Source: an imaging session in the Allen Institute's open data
# Deep visual cortex follows the eye while the mouse gives up the task

For 39 minutes in the middle of this session, a trained mouse stopped doing its job. It ran on its wheel and reported one of 222 picture changes. Excitatory cells deep in its primary visual cortex hardly registered the lapse. What moved them was much smaller: the position of the eye. A shift of about five degrees changed the typical cell's response to its favourite picture about threefold, and could give a cell a different favourite.

A second, smaller group of cells worked in the opposite phase. They stayed quiet while a particular picture was on the screen, fired in the grey pause after it, and fired more as that picture was repeated.

## The cells and the experiment

The recording covers 104 excitatory cells, 375 µm below the surface of the primary visual cortex of one four-month-old male mouse. The depth and the large, well-spaced cell bodies suggest upper layer 5. Pyramidal cells in that layer are known to combine input from the layers above and send the result to other cortical areas and to the thalamus, midbrain and striatum. The cells carried the calcium indicator GCaMP6f and were imaged 31 times a second. Response sizes are given as ΔF/F, the percentage rise above resting brightness, with the glow of surrounding tissue subtracted.

For an hour, one of eight natural pictures flashed for a quarter of a second, with half a second of grey between flashes. After a variable number of repeats the picture changed, and a prompt lick earned water. About 4% of flashes were left out. The mouse had seen these pictures in 12 earlier sessions. Five minutes of grey screen came before and after the task, and ten showings of a 30-second film ended the session.

Sixty cells, called flash cells here, rose reliably by at least 3% ΔF/F to one or more pictures. Their median response to the best picture was 13% ΔF/F, and it was half complete 0.12 s after the picture appeared. The code was sparse, as is usual in this cortex: each picture drove 10 to 23 cells, and 25 flash cells answered only one picture.

## 1. A few degrees of gaze turn cells on and off

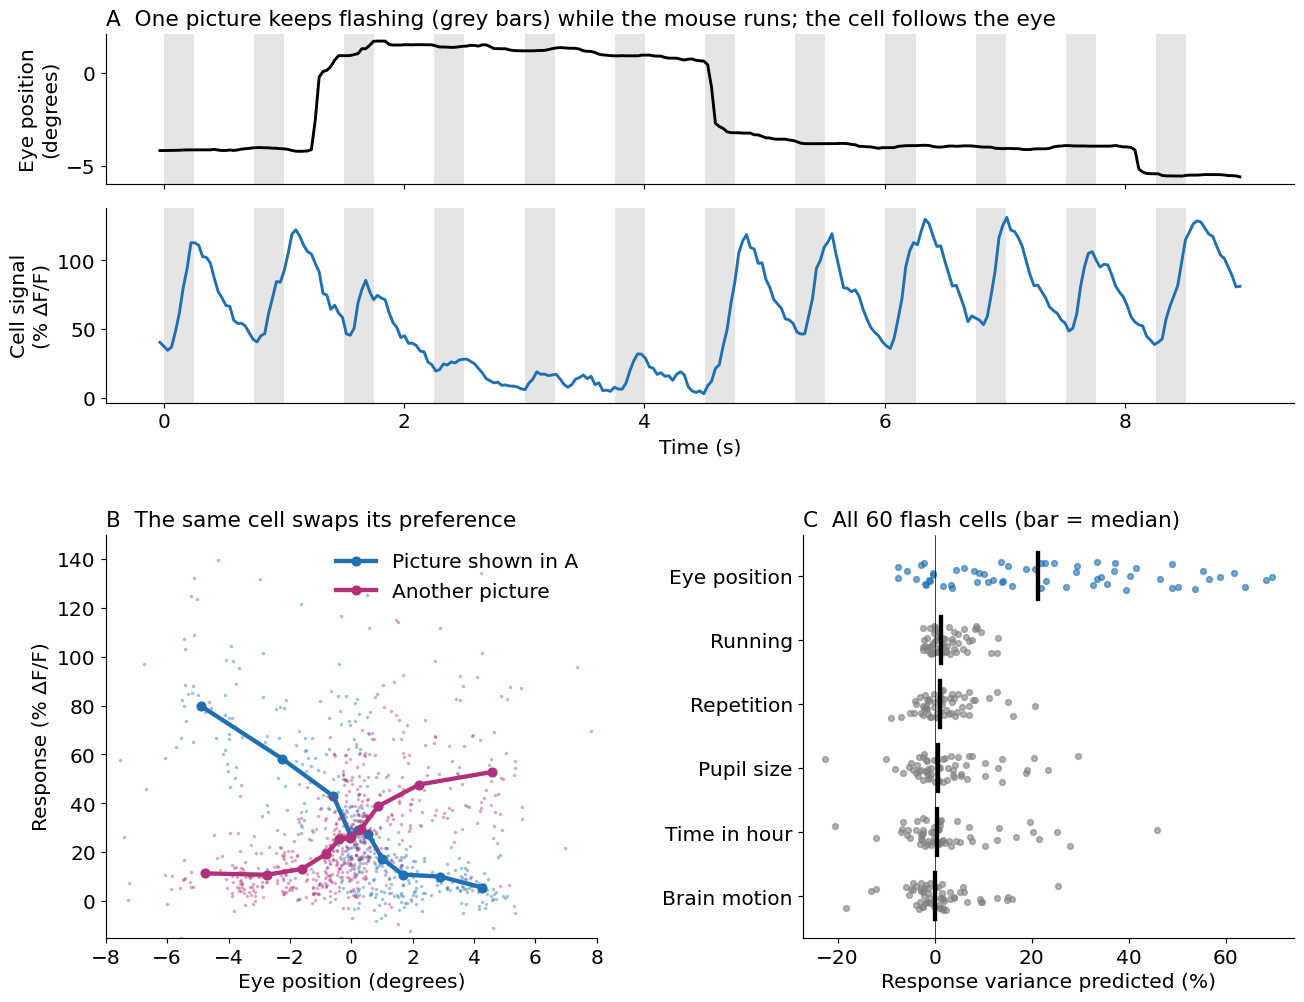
The mouse's head was fixed, but its eye jumped sideways about ten times a minute, typically by four degrees, and then lingered. Nine flashes in ten found the eye within a range about eight degrees wide. These angles assume a standard eye size and are approximate.

That small range mattered a great deal. The cell in panel A, a strong example, answered every flash, nearly stopped when the eye moved, and resumed when the eye came back. Across flash cells, the response to the best picture differed by a median factor of about three between the quarter of flashes with the eye furthest to one side and the quarter with it furthest to the other. Those positions were about five degrees apart. In 41 of the 60 cells the difference was more than twofold.

Horizontal eye position predicted a median 21% of the flash-to-flash variance in a cell's response, and up to 69%, on stretches of the session not used to make the prediction. It beat chance in 48 cells. Running speed, pupil size, repetition, time in the session and movement of the brain each predicted a median of about 2% or less (panel C). With all of them allowed for, eye position still added 20%. Running did raise responses, by about a quarter for every 20 cm/s, but that was small beside the swings caused by gaze.

The likely mechanism is simple. A cortical cell watches a fixed patch of retina, and an eye movement slides a different piece of the picture into that patch. An edge that fitted the cell's receptive field no longer fits. The alternative is a non-visual signal that turns the cell up or down with eye position. This cortex is known to receive non-visual input about eye movements from the pulvinar nucleus of the thalamus (Nature, 2022; PMC9534749).

In favour of the retinal account, the direction of the effect depended on the picture. Of 26 cells that were sensitive to gaze for at least two pictures, 11 preferred opposite eye positions for different pictures. As the eye crossed about nine degrees, the cell in panel B fell from 80% to 6% ΔF/F for one picture and rose from 11% to 53% for another. A general change of gain, or a cell slipping out of focus, could not do both.

Sliding pictures are not the whole story, however. Of the 41 strongly modulated cells, 33 favoured the same side. Seven of the eight pictures drove the population harder with the eye on that side, nearly twofold overall, although the film showed no clear bias. Even on the blank screen, where most flash cells were nearly silent, jumps toward that side excited 18 of them and more than tripled the group's inferred firing for a second. Jumps the other way did almost nothing. A directional signal from outside the retina could do this, but so could the edge of the screen moving across receptive fields, which were not mapped.

## 2. An eye movement looks partly like a new picture

Because the eye moves the image for all cells at once, it makes them fluctuate together. Among pairs of well-separated cells driven by the same picture, 14% had strongly correlated responses from flash to flash, with a correlation above 0.4. Allowing for eye position left 4%. Allowing for running and pupil size instead left 13%. Many pairs that looked like a tightly coupled team were probably just following the same eye movements. The average correlation barely changed, from 0.14 to 0.13, so a weak shared fluctuation has some other source.

The pattern across the population shifted accordingly. Two successive flashes of the same picture evoked patterns with a median correlation of 0.42 when the eye stayed still. After an eye movement of more than four degrees this fell to 0.18. After a real change of picture it was about zero. By this measure a large eye movement carried the population roughly halfway to a different picture.

A readout trained to name the picture with the eye far to one side was right 95–96% of the time on that side. At the other extreme it scored 52% or 81%, depending on the direction of transfer. Trained on all eye positions, it scored 95% overall, against 12.5% for guessing.

The identity of the picture therefore survives, but twelve sessions of experience had not made these cells indifferent to its position. This poses a problem for any later circuit that detects change by comparing one flash with the last. It could pool over many positions, or it could be told that the eye has moved. The recording does not show which solution the mouse uses.

## 3. Ten cells fire in the pause after particular pictures

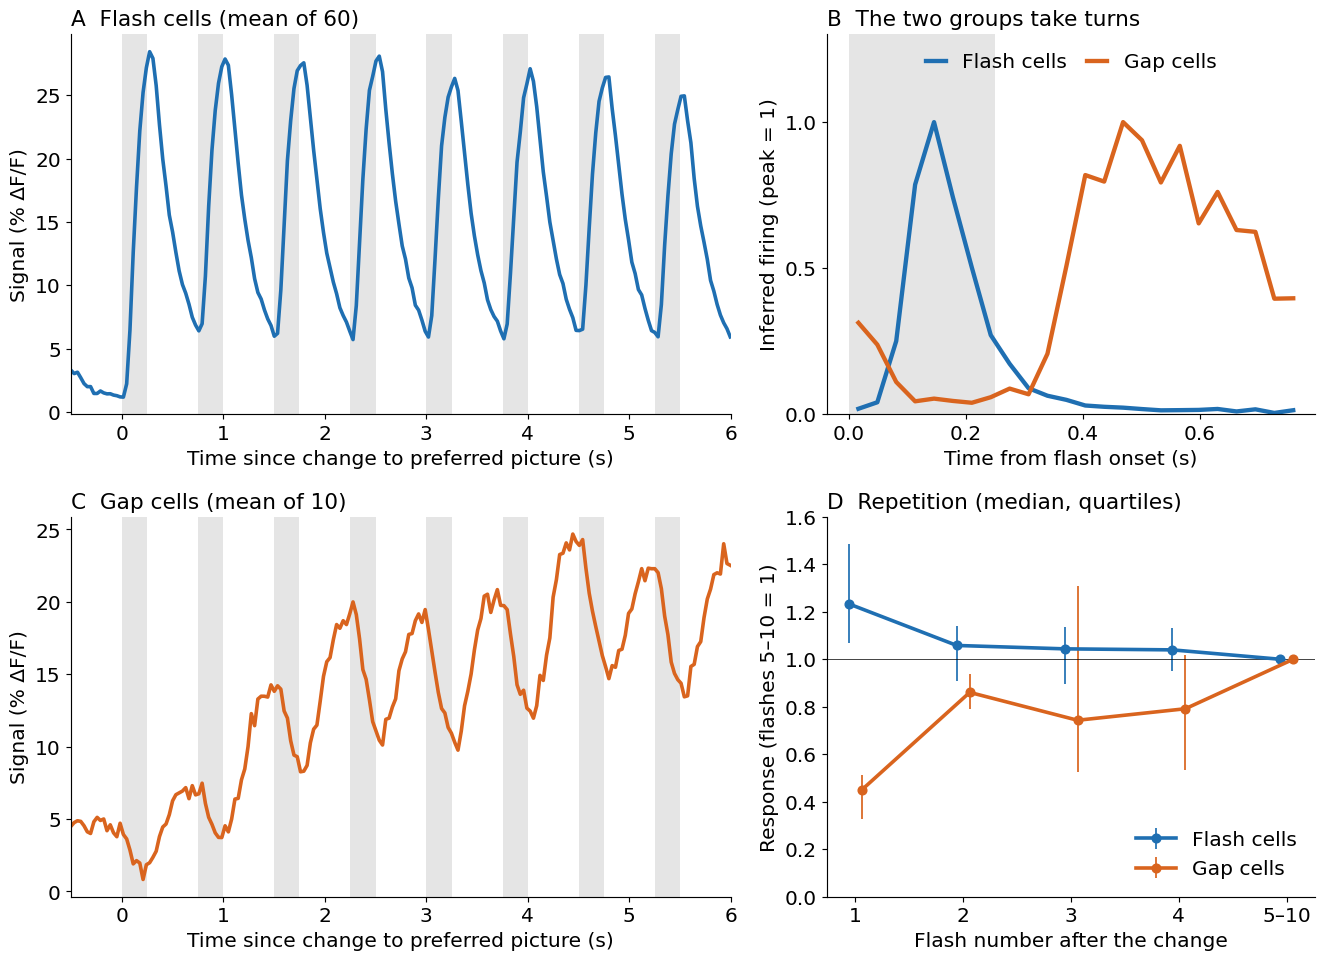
Ten cells, called gap cells here, brightened during the grey pause. Their signal rose by a median 7% ΔF/F and was half complete about 0.22 s after the picture had gone. This cannot be calcium left over from the flash, which would be falling by then. The surrounding mesh of axons and dendrites showed almost no such rise.

Flash cells and gap cells took turns (panel B). While its preferred picture was on the screen, the median gap cell fired at only about 4% of the rate it reached in the pause, judging by firing inferred from the calcium signal. The picture may actively suppress them: eight fired less during it than on the long grey screen after the task, though only four fired less than on the one before.

The cells did more than return to a resting rate when released. Their firing in the pause was a median 5.6 times their rate on the long grey screens, or about three times if only the later, busier one is counted. It was also about seven times higher after the preferred picture than after the others, although the grey screen itself was always the same. Six gap cells preferred one and the same picture, and three shared a second. Two were also strong flash cells for other pictures. Firing in the gap thus describes how a cell meets a particular picture, and need not mark a separate cell type.

Electrode recordings in this task have found cells that are suppressed by pictures and active between them, more often in the deeper layers (Science Advances, 2025; PMC12094227). Those cells tended to have high spontaneous rates and to carry relatively little information about the picture. Two gap cells here likewise rose after most pictures, but the other eight rose after only one or two. Calcium imaging favours bursts, so it may pick out the selective members of a larger group.

One plausible mechanism is rebound: a picture inhibits the cell, and the cell overshoots when the inhibition ends. Another is that removing a picture delivers its photographic negative to an adapted retina, and the negative suits the cell. Gap responses were too irregular for eye position to predict much of their variance, but their average size depended on it. Six of the ten changed reliably with gaze, five of them more than threefold. Either mechanism could produce this, if it is tied to a small patch of the picture.

## 4. Repetition weakens flash cells and strengthens gap cells

Flash cells adapted modestly. Once the lingering calcium from the previous flash is allowed for, their response on the fifth to tenth flashes was a median 19% smaller than on the first (panel D). Most of the loss came by the second flash. Forty-six of the 60 cells declined, and the decline held after allowing for gaze and running. Its size is less certain than its direction: inferred firing, which tends to miss small responses, fell by 64%. Depression of recently used synapses is the usual explanation, and models built on it reproduce both cell activity and the errors of mice in this task (PLoS Computational Biology, 2021; PMC8480767).

Gap cells went the other way (panels C and D). The first pause after a change to the preferred picture drew a weak response. By the fifth to tenth pauses the response was 2.1 times larger, with a 95% interval of 1.4 to 3.8. Nine of the ten cells grew, and the largest step came between the first and second pauses. The growth persisted when the mouse ran steadily with a still eye. It also persisted when little calcium remained from earlier activity, which argues against a simple pile-up in the indicator. Cells picked in one half of the trials grew in the other half too, but by very different amounts in the two halves, 1.4-fold and 4.9-fold.

Repetition therefore shifts activity in this patch of cortex from the picture toward the pause. A new picture gives a strong flash response and a weak echo, and an old one gives a slightly weaker flash response and a stronger echo. Other work has found that some pyramidal cells in this area grow more responsive during sustained stimulation while others fade, depending on which inhibitory cells dominate their input (Nature Communications, 2022; PMC8873261). A reasonable guess here is that a single process, the tiring of the pathways a picture drives, both weakens flash cells and releases the cells those pathways oppose.

The echo is a short-lived trace and shows little sign of being a prediction. When the picture changed, the old picture's gap cells as a group showed no reliable extra firing in the very next pause. When a flash was omitted, three gap cells kept firing at 80% or more of their usual rate, while the other seven fell to less than half. Only one cell of the 104, itself a gap cell, brightened reliably by more than 1% ΔF/F during omissions. The population gave no burst of surprise at the missing picture.

## 5. The cells keep reporting when the mouse stops

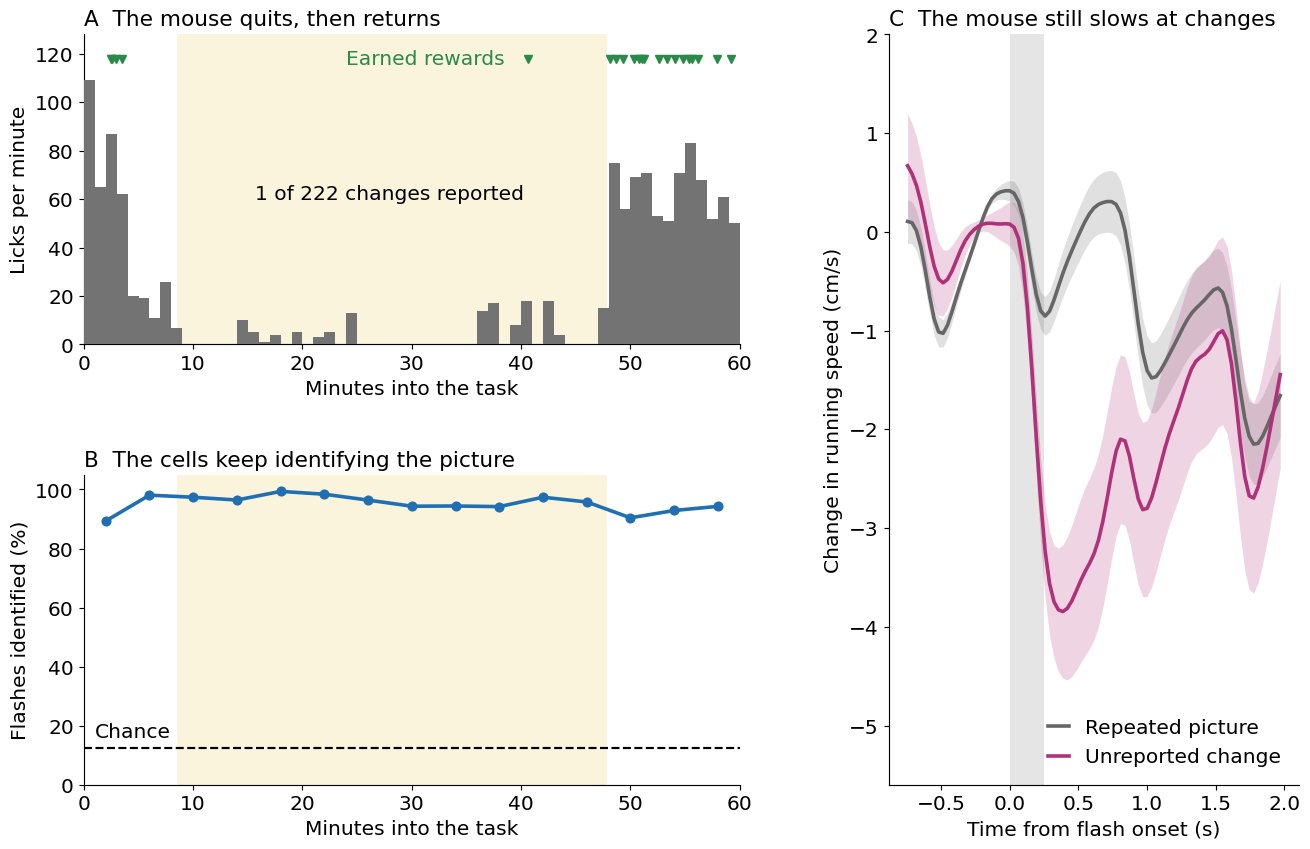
The mouse earned only 21 of 272 available rewards. It licked at the start but caught only 4 of 27 changes, nearly stopped from about minute 9 to minute 48, and then returned to catch 16 of the last 23. In that final spell it began a bout of licking about every four seconds, so some of those successes were probably lucky. The lapse was not drowsiness. The mouse ran at an average of 24 cm/s through it, with a pupil wider than at the start.

A readout of the cells identified the picture on 96% of flashes during the lapse, compared with 92–94% in the licking periods. It named the new picture on 220 of the 222 changes in the lapse. The population response was about 10% smaller in the licking periods, but that difference went with gaze, running and repetition. Allowing for these left a difference of between −1% and +8%, depending on how slow drift is treated.

The changes also seem to have reached the motor system. After 209 changes with no lick nearby, the mouse slowed by an average of 3.4 cm/s within the next 0.8 s (panel C). After repeats that came at comparable times it slowed by less than 1 cm/s. The braking appeared in each third of the lapse. It could be a remnant of the trained habit of stopping to lick, or a simple orienting reaction.

Misses did not come from a weak cortical response. Missed changes evoked responses about a third above those to repeats. Rewarded changes evoked less, but the mouse had usually almost stopped running by then, and among slow trials successes and misses did not differ reliably. Successes were too few to say more. The failure to lick most likely arose beyond these cells, perhaps in circuits that decide whether water is worth the effort.

## 6. Single cells drift over the hour while the code holds

Thousands of flashes did not wear the population down. With gaze, running and repetition allowed for, the median flash cell changed by +10% over the hour, which was not distinguishable from zero. Individual cells were much less steady. Twenty-two grew reliably and 13 shrank, some by as much as their whole average response.

These changes largely cancelled. A readout trained on the first quarter of an hour still named 89% of the pictures in the last quarter, against 93% for one trained on the last quarter itself.

It would be unsafe to call the drift plasticity. Cells whose resting brightness rose also tended to gain response, with a rank correlation of 0.46, as expected if the focal plane crept through the tissue. The pupil also widened by 15% over the hour. Some of the drift is probably optical, and some may reflect a slow change in arousal.

## 7. Most quiet cells were waiting for something else

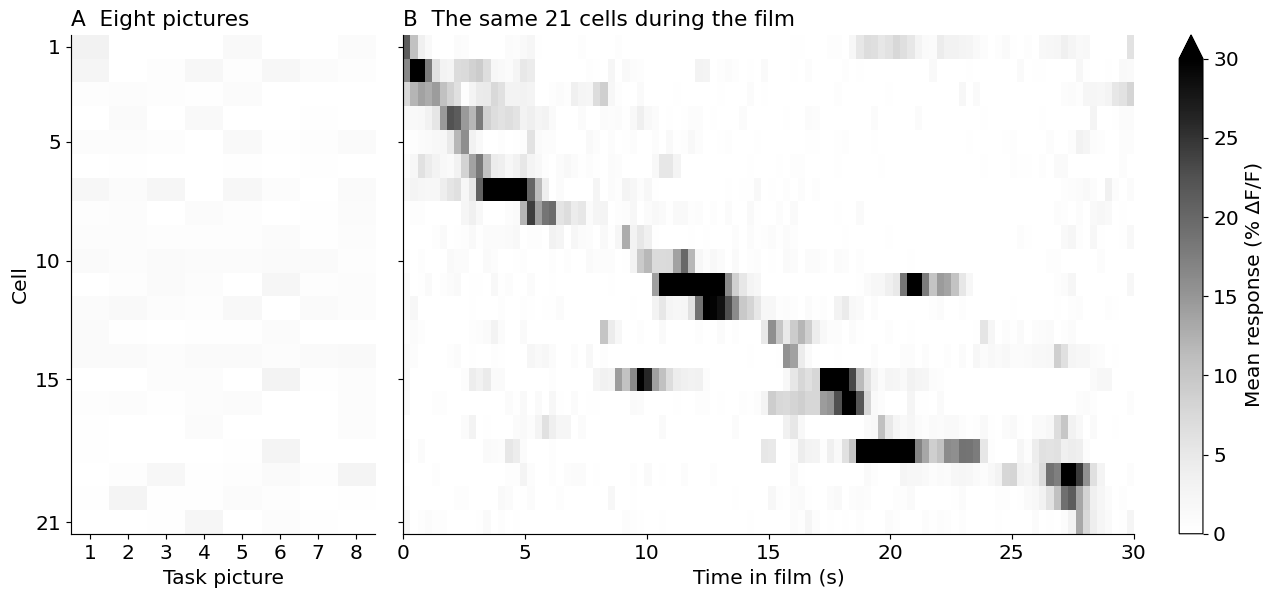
Besides the flash and gap cells, four cells held a modestly raised level of activity during runs of a particular picture. That left 32 cells with little to say about the task. The film woke 21 of them. Their best picture response had been a median 1.4% ΔF/F, whereas their best moment in the film evoked 21%, and 137% in one cell. The typical cell was active for roughly one second of the thirty, at a time that recurred in about half the showings, and different cells chose different moments.

Judging by inferred firing, the film drove the whole population about 1.8 times as strongly as the last ten minutes of the task. In all, 73 cells had a repeatable film response of at least 10% ΔF/F. The size of a cell's picture response said little about the size of its film response, with a rank correlation of 0.17.

Only 11 cells had no sizeable response to anything shown. All of them produced occasional calcium transients, so they were alive. Nine had tiny picture responses, too small to separate confidently from the glow of neighbouring tissue.

The simplest explanation for the film's advantage is narrow tuning, which would also make gaze so powerful. Eight still pictures offer each receptive field only a few patterns, while a film offers hundreds and adds motion. Long familiarity might also have suppressed responses to the pictures, but a single session cannot test that. In this mouse, a deep cell that looked silent or unreliable may often have been a selective cell whose preferred pattern was not, at that moment, on its patch of retina.

